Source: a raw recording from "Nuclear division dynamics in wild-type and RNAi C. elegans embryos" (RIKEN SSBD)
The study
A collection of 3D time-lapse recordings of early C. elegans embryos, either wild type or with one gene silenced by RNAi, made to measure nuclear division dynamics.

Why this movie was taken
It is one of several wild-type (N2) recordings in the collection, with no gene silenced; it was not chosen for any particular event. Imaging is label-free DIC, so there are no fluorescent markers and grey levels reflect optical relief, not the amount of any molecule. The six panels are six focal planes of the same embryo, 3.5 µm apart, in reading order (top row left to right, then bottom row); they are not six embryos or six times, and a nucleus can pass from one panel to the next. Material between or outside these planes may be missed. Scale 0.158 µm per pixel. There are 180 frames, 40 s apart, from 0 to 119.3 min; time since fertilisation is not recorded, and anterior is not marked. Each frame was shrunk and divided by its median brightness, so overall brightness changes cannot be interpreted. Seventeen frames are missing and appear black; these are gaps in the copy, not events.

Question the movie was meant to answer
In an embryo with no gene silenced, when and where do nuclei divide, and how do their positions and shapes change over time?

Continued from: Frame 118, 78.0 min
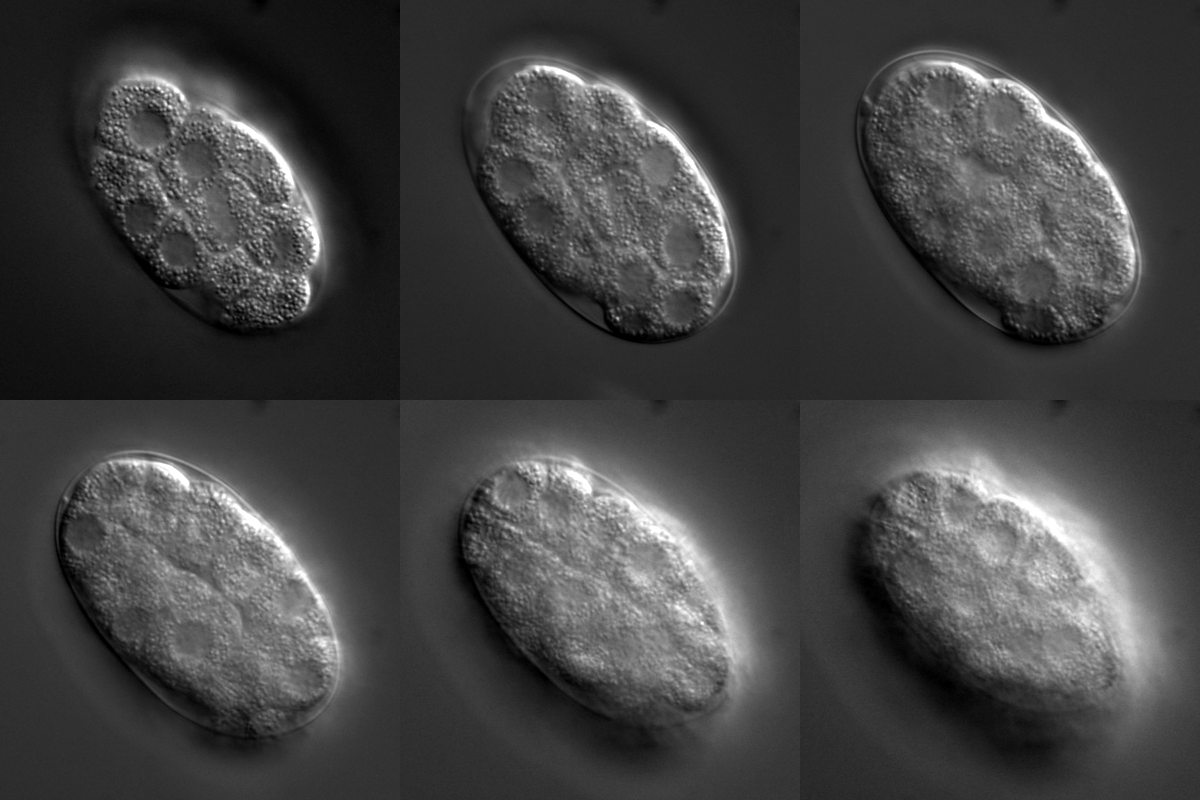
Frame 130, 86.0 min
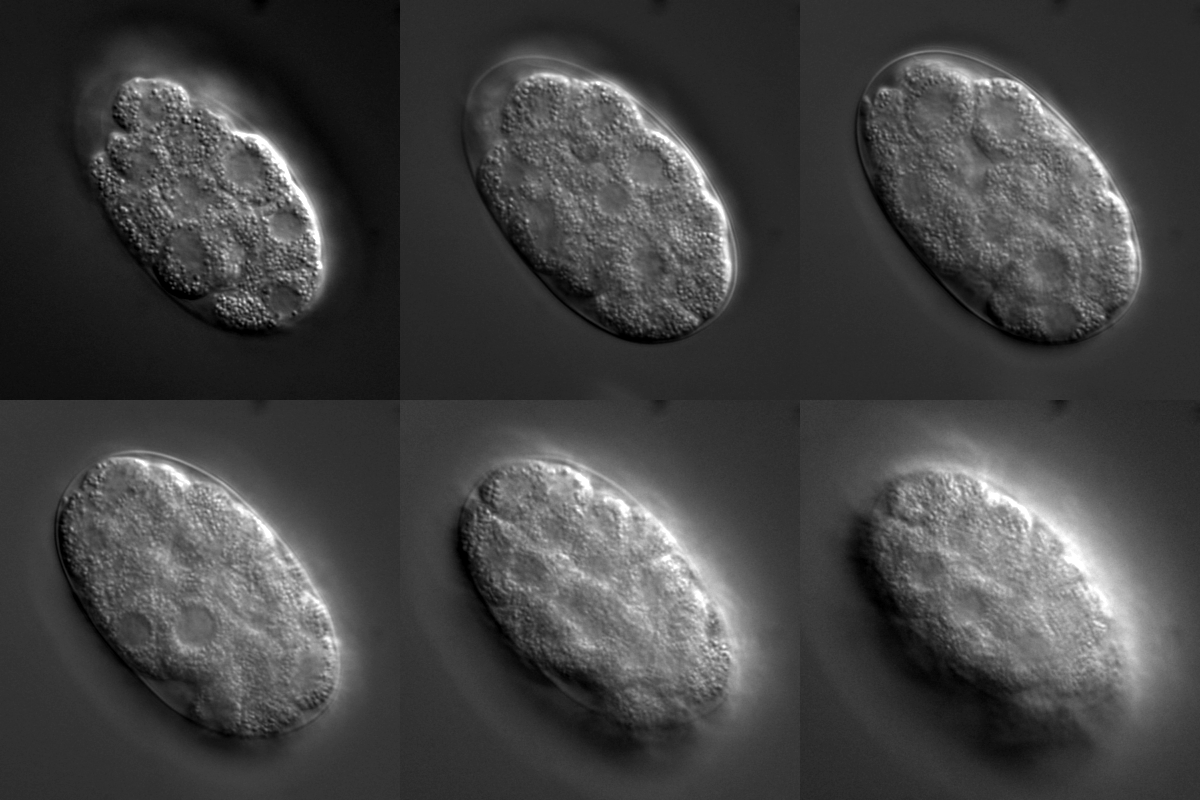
The AB descendants are now entering their sixth round of mitosis, about 22–24 min after the fifth, against about 17 min for the round before. Several anterior nuclei were still round at 83.3 min, then lost their crisp outlines in shallow and deep planes by 84.6–86.0 min, consistent with envelope breakdown. Anterior cells have rounded into lobes, opening deep clefts and pulling away from the shell in the first two planes, probably through mitotic cortical tension. Completed AB cleavages are not resolved.

Both C daughters divided just beforehand. The anterior one was already elongating at 78.0 min and a new nucleus re-formed beside it by 80.0 min; the posterior-dorsal one lost its nucleus between 78.6 and 80.0 min, bulged, and was cut by a sharp boundary by 81.3 min, with nuclei on either side. With MS and P3 divisions counted, the embryo has perhaps 28 cells.

The E daughters have sunk further in, with their envelopes intact. The nucleus in the fourth plane now lies about 12.5 µm from the ventral outline, twice its distance at 61 min, and its sister in the third plane has also moved dorsally. A ventral notch opened beside them from about 83 min, between rounded neighbours, and another nucleus lies between the deeper E cell and the ventral surface. This is best read as gastrulation: the gut founders internalising, probably by apical actomyosin contraction known from other work, while neighbours close over them.

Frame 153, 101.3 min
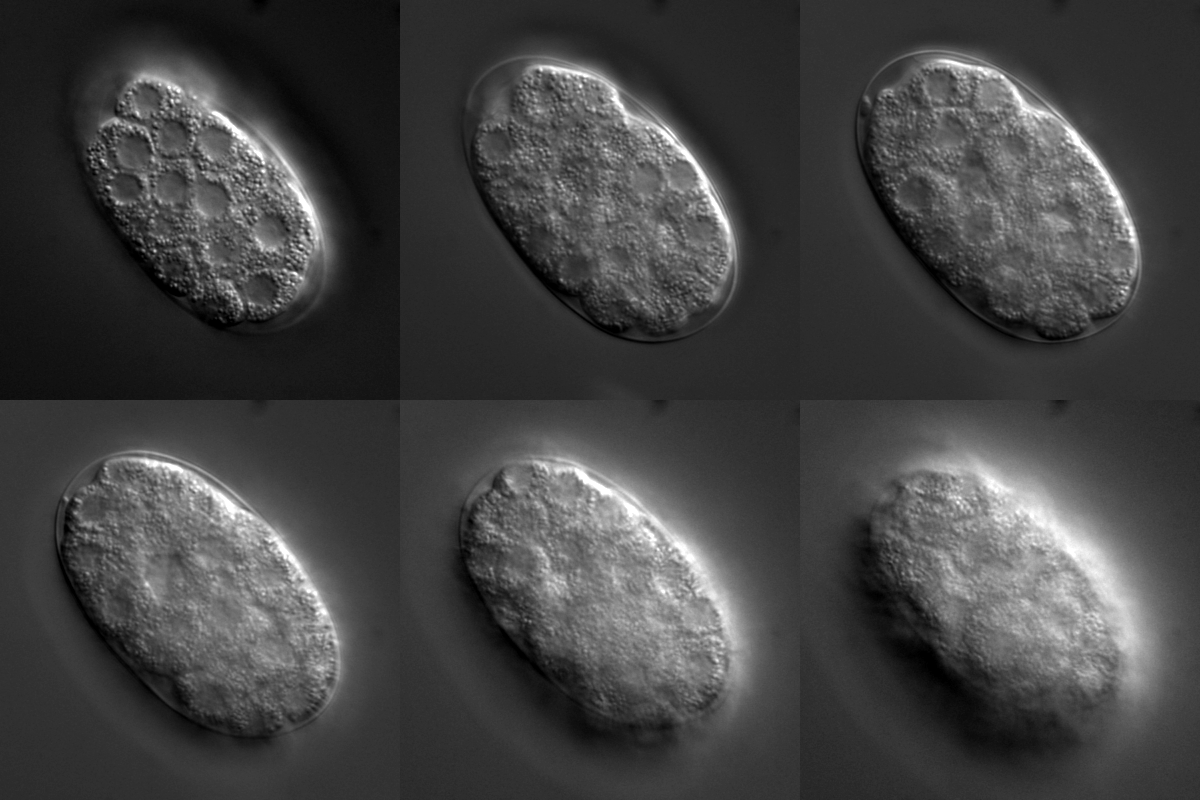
The AB lineage has probably completed the sixth division round, taking the embryo from about 28 to roughly 44–48 cells if all its members divided. Vague mitotic patches gave way to small, discrete nuclei in the first plane from 89.3 min, most by 93.3 min. About ten smaller, closely packed nuclei now lie there, against about six at 86.0 min. They remain intact about 15 min after breakdown, so the next AB round is not evident. Because the embryo is not growing, each division yields smaller cells; in other work, AB cycles lengthen as cell volume falls [PMC4309120]. Anterior lobes have flattened into a smoother sheet, probably as mitotic tension relaxed and adhesion resumed, although an anterior-dorsal step persists. One posterior-most shallow nucleus has stayed round throughout the AB wave, as expected of a C descendant born near 82 min.

The E daughters divided inside the embryo. The deeper one lost its nuclear outline at about 89–91 min and its posterior sister by 93 min, some 37–40 min after E's own breakdown, far longer than the AB or MS cycle. In other work, Ea and Ep take 40–42 min, partly because of the inhibitory kinase WEE-1.1 [PMC4152275]. The ventral notch beneath them shallowed between about 92 and 97 min and had nearly closed by 100 min, consistent with neighbours sealing over the ingressed gut founders. A sharp clear slit in the third plane, in the posterior half, has kept its place since about 91 min and is probably a gap between cells, not a spindle.

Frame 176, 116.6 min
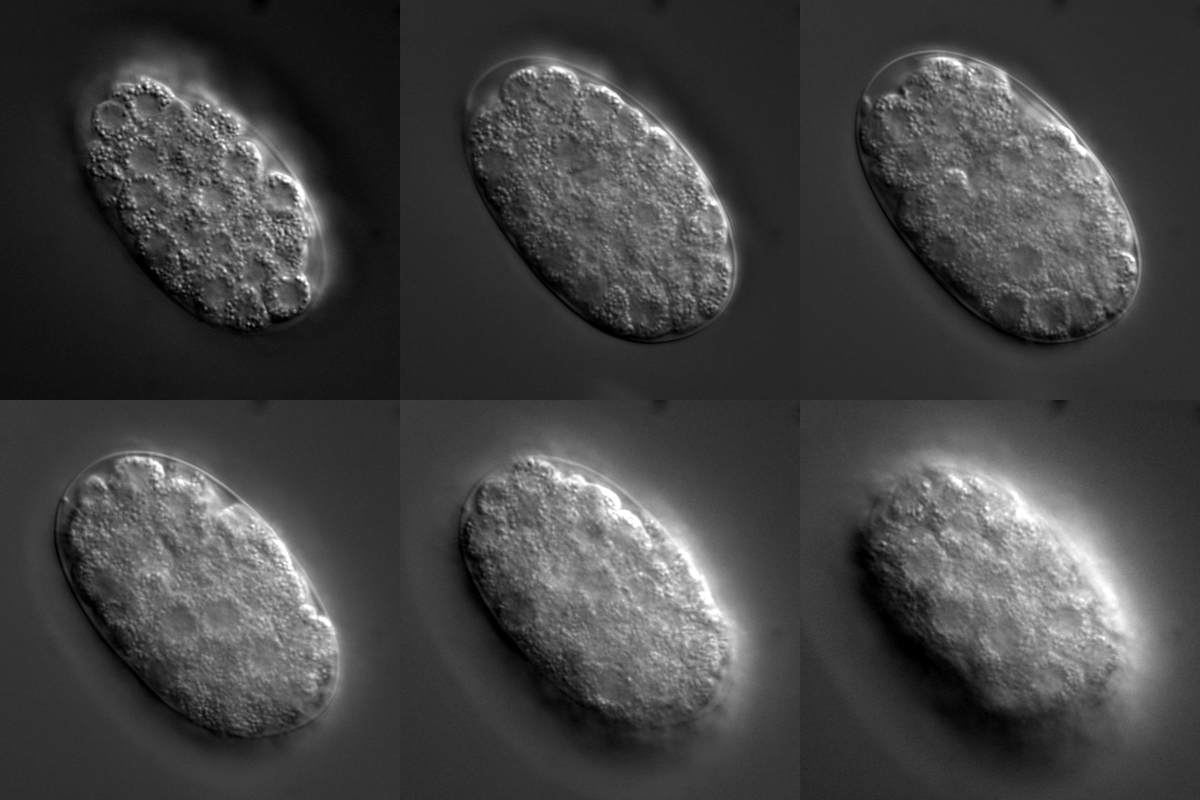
The AB lineage has probably gone through the seventh round of division, which would bring the embryo to roughly 80–90 cells if every member divided; not all cleavages are resolved. Most first-plane nuclei were discrete at 104.0 min. One large posterior-dorsal nucleus became irregular by 106.6 min, and by 109.3 min several had lost their outlines, consistent with envelope breakdown about 22–24 min after the sixth round. The cycle has therefore kept roughly its previous length.

Mitotic rounding and furrowing probably opened the dorsal gap and turned the anterior-dorsal step into a chain of small lobes by 114.0 min. Smaller nuclei are now re-forming within them.

The posterior-most shallow cell lagged: its nucleus was intact until 110.6 min and gone by 112.0 min, and two smaller nucleated cells lay there by 114.0 min. It is probably a C descendant. It had kept one nucleus since about 82 min, so its cycle was near 30 min, longer than the AB cells' 23.

Three or four discrete nuclei now occupy the interior posterior to mid-embryo, in the third and fourth planes, where the E daughters were lost from view after ingressing. Four is the number expected if both divided, so these are probably their descendants. They stayed intact while the AB wave passed outside them, as expected of the slower gut lineage.

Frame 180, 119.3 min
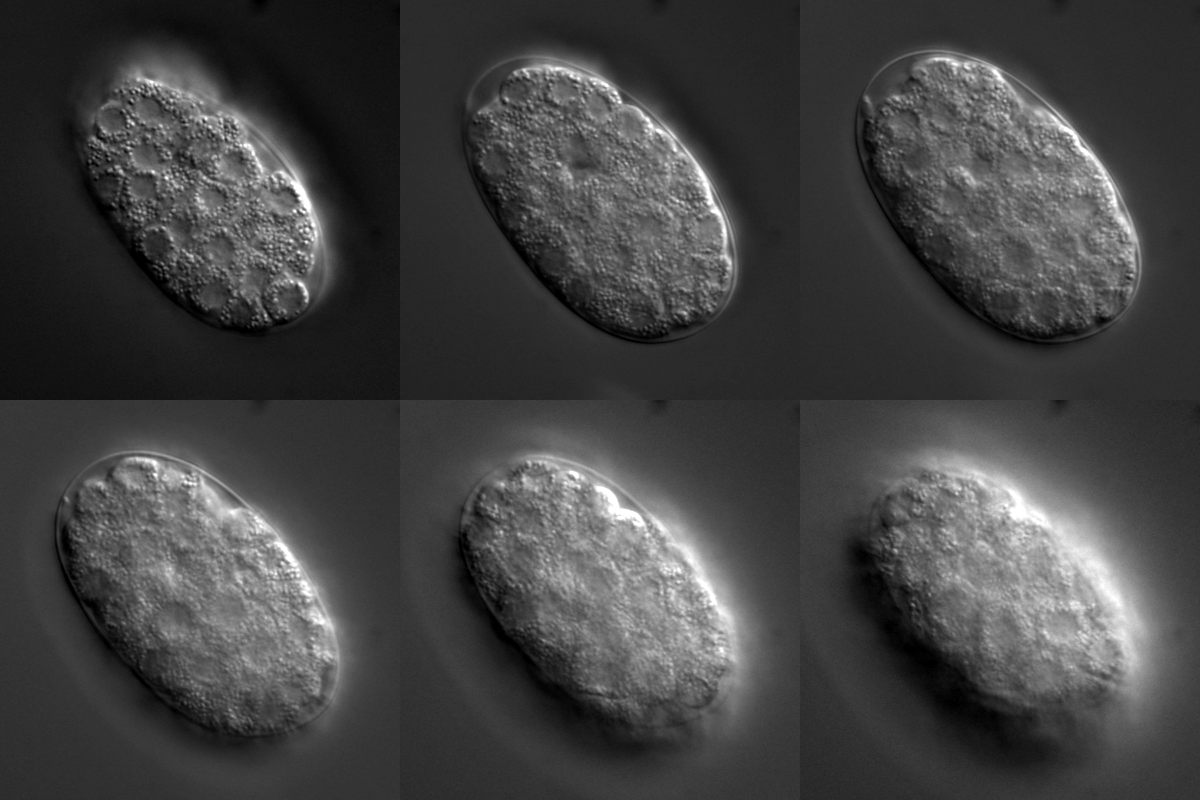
The shallow descendants of the AB lineage, with neighbouring posterior cells, have settled back into interphase, probably completing the seventh AB round. Their re-formed nuclei have become larger, rounder and more granule-free in the first plane, clearest from 118.0 min, consistent with nuclear import and chromatin decondensation. No new wave of envelope breakdown is evident there.

The cells are compacting as they did after earlier rounds. Much of the dorsal flank has flattened into a smoother contour in the second and third planes, probably through falling cortical tension and renewed adhesion. An anterior-dorsal cleft persists in the deeper planes, and the small posterior-most cell stays rounded with its nucleus intact, so relaxation is uneven.

The interior nuclei in the third and fourth planes, probably E descendants, keep their places to the end. They look slightly fainter at 119.3 min, but no more so than in several earlier frames, so there is no sign that they are entering mitosis. The gut precursors thus remain in interphase inside the embryo while their neighbours have just divided.

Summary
The *C. elegans* embryo partitions a fixed volume within a rigid shell through lineage-specific divisions. At 0 min the joined pronuclei lay off-centre, probably toward the posterior. They were central by 1.3 min, and the zygote had cleaved unequally into AB and P1 by 7.3 min. AB divided before P1, and the skew of its spindle helped create the four-cell rhombus (about 21–22 min); in other work chiral actomyosin flow drives that skew [PMC7394549]. ABa and ABp lost their nuclear envelopes together near 30 min, followed by EMS near 33 min and P2 by 36.7 min, giving about eight cells at 39.3 min.

Further AB breakdown waves came near 44, 61–62, 85 and 107–109 min. Between them, nuclei re-formed, swelled and moved while cells flattened against neighbours, probably as cortical tension fell and adhesion resumed. Meanwhile the two E daughters, born near 54 min, kept intact nuclei through two AB waves, moved inward from about 70 min and divided inside near 89–93 min: gastrulation of the gut lineage. By 119.3 min many small nuclei had re-formed, in an embryo of perhaps 80–90 cells. PAR polarity, dynein-driven spindle positioning and actomyosin produce this pattern in other work; none was imaged here.

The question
Largely answered for the early embryo, partly for the later one. Until about 40 min, division timing is clear to within one or two frames. The zygote divides off-centre, AB descendants divide nearly together, and P1, EMS and P2 lag by about 2, 3 and 6 min (18.0, 33.3 and 36.7 min). Nuclei re-form small, become round and enlarge, sometimes turn oval, then lose their outlines at breakdown. They shift by centration and cell repacking: compare 0.0, 26.7 and 39.3 min. Later, the AB waves remain detectable (62.6, 86.0, 109.3 min), the E and C daughters can be followed to their next division, and interphase nuclei become smaller (119.3 min). Late cell counts, MS descendants, P4 and many AB identities remain uncertain because of spaced planes, missing frames and unlabelled chromatin.

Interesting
1. The AB cycle slows in steps. Breakdown intervals were about 13–14 min for three cycles, then about 17, 23 and 23 min. Bursts of cell movement in three other wild-type recordings of this collection are spaced in the same way (about 13–14, 13–14, 15–17, 17–19, then 25–28 min), so I am fairly confident. In other work AB cycle length rises as cell volume falls, including in embryos of altered size [PMC4309120]; why it rises faster after 62 min is open. Lineage tracing with labelled histone and a replication reporter, with and without *chk-1* RNAi, would show whether S phase lengthens.

2. The cells rolled inside the stationary shell between 30.7 and 31.3 min, as the AB spindles elongated and EMS sank. A comparable burst of movement marks the same division in the other wild types, though I did not establish that it is a roll there. Its cause is unknown: spindle pushing and chiral cortical flow are both possible. Imaging tubulin and myosin, after mild *ect-2* or *rga-3* RNAi to change chiral flow [PMC4269833] or with the shell removed, could separate them.

3. The E daughters sank while in interphase. The deeper nucleus went from about 6 to 12.5 µm from the ventral outline between 61 and 85 min, and broke down only at about 89–91 min, a cycle of some 37–40 min against 23 min for AB. The track is continuous, so I am fairly confident, although identity rests on position and birth. The delay may give them time to ingress before mitotic rounding, but *wee-1.1* mutants, whose Ea and Ep cycle faster, still develop normally [PMC4152275]. Membrane and myosin imaging in that mutant would show whether a shorter cycle changes how they ingress.

